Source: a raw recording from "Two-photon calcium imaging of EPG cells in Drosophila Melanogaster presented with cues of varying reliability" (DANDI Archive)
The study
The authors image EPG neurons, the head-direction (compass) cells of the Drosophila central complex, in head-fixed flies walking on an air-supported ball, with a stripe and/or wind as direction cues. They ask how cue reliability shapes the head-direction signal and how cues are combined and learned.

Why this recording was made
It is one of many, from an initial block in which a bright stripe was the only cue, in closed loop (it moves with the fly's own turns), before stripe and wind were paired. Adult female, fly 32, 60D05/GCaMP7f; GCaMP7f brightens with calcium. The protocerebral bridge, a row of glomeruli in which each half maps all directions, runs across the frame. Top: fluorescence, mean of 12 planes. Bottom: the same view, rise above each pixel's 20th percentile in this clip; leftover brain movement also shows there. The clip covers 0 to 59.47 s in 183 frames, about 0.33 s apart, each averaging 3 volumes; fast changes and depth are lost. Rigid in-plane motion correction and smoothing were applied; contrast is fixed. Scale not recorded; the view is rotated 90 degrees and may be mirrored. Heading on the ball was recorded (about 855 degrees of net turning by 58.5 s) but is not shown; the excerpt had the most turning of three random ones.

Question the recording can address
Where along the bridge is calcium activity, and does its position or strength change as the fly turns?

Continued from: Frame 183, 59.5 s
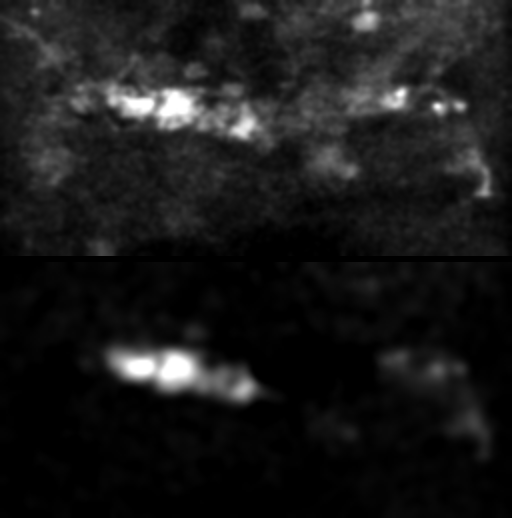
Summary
EPG neurons hold the fly's heading as a calcium bump on the ellipsoid-body ring, and the bridge shows it twice. From other work, local excitation and broad inhibition sustain the bump, PEN input shifts it, and ring neurons tie it to the stripe.

Both copies moved toward the map's seam from 2 to 8 s, paused until about 12 s, then retreated by 15 s. After weak, spread activity near 17 to 18 s, a strong bump formed across the seam by 19.6 s, so it probably wrapped. It rocked and weakened through 31 s, strengthened, and reached the curved half's central glomeruli by 35.3 s. It then crossed the seam continuously at 43 to 45.4 s, strengthened at 49.7 s, and spread and weakened at 53.9 s. From 55.5 s it rocked strongly around the central glomeruli again. With the 17 s wrap, the bump travelled about 860 degrees, matching the 855 degrees the fly turned by 58.5 s. The match slipped in between, most clearly at 17 to 18 s and from 48 to 55 s.

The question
Largely yes for position, not for strength. EPG activity appears as one group of neighbouring glomeruli in each half, and the two groups move together. At 0.0 s they occupy the arch and central glomeruli of one half and the middle of the other. By 35.3 s they have shifted, and at 19.6 and 45.4 s activity sits at opposite ends of each half, as a joined ring predicts. The 43 to 45.4 s crossing is clearest; the 17 s route is inferred, but the fly's onward turning then supports it. Set beside the ball record, sampled every 1.5 s, the bump follows the fly's net turning and several reversals, such as those at 12 to 15 s and 40.5 to 42 s. Strength is low at 18, 31 and 53.9 s and high at 35.3, 49.7 and 55.5 s, but shows no clear relation to turning rate at this sampling. The dips at 11 to 12 and 47 to 48 s fall when the fly hardly turned, but patches outside the bridge dimmed too, so depth motion may contribute. The movie cannot separate stripe from self-motion input.

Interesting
1. Several small spots and patches beside or outside the bridge follow bump position: two near the midline, two in the compact half's poorly sampled stretch, and one patch above the midline that brightens when the bump lies across the seam. These five also follow it in this fly's wind-only recording, whereas a bright patch above the compact half does so in neither. They are probably neurites or somata of heading-tuned EPG cells, so not all brightening outside the bridge is depth motion. Moderate confidence. Test: use the separate planes and trace each cell.

2. The bump slips relative to the ball. Near-identical bump positions at 19.6 and 49.0 s belong to headings about 170 degrees apart. Twice activity weakened and spread before the bump re-formed elsewhere; at 54 to 55.5 s it moved about two glomeruli onward while the fly turned back about 35 degrees. This could be loss of drive followed by re-anchoring to the stripe. Moderate confidence in the slip, low in the cause. Test: compare bump, ball and stripe position at full rate, then vary stripe contrast.

3. The curved half dominates at 35.3 and 59.5 s, but the halves are more even at 0.0 s. Both imbalances occur when the other copy lies in its dim, poorly sampled stretch, so uneven labelling or sampling is likeliest; unequal EPG activity is possible. Test: normalise each glomerulus, take an anatomical stack and repeat with the fly re-tilted.

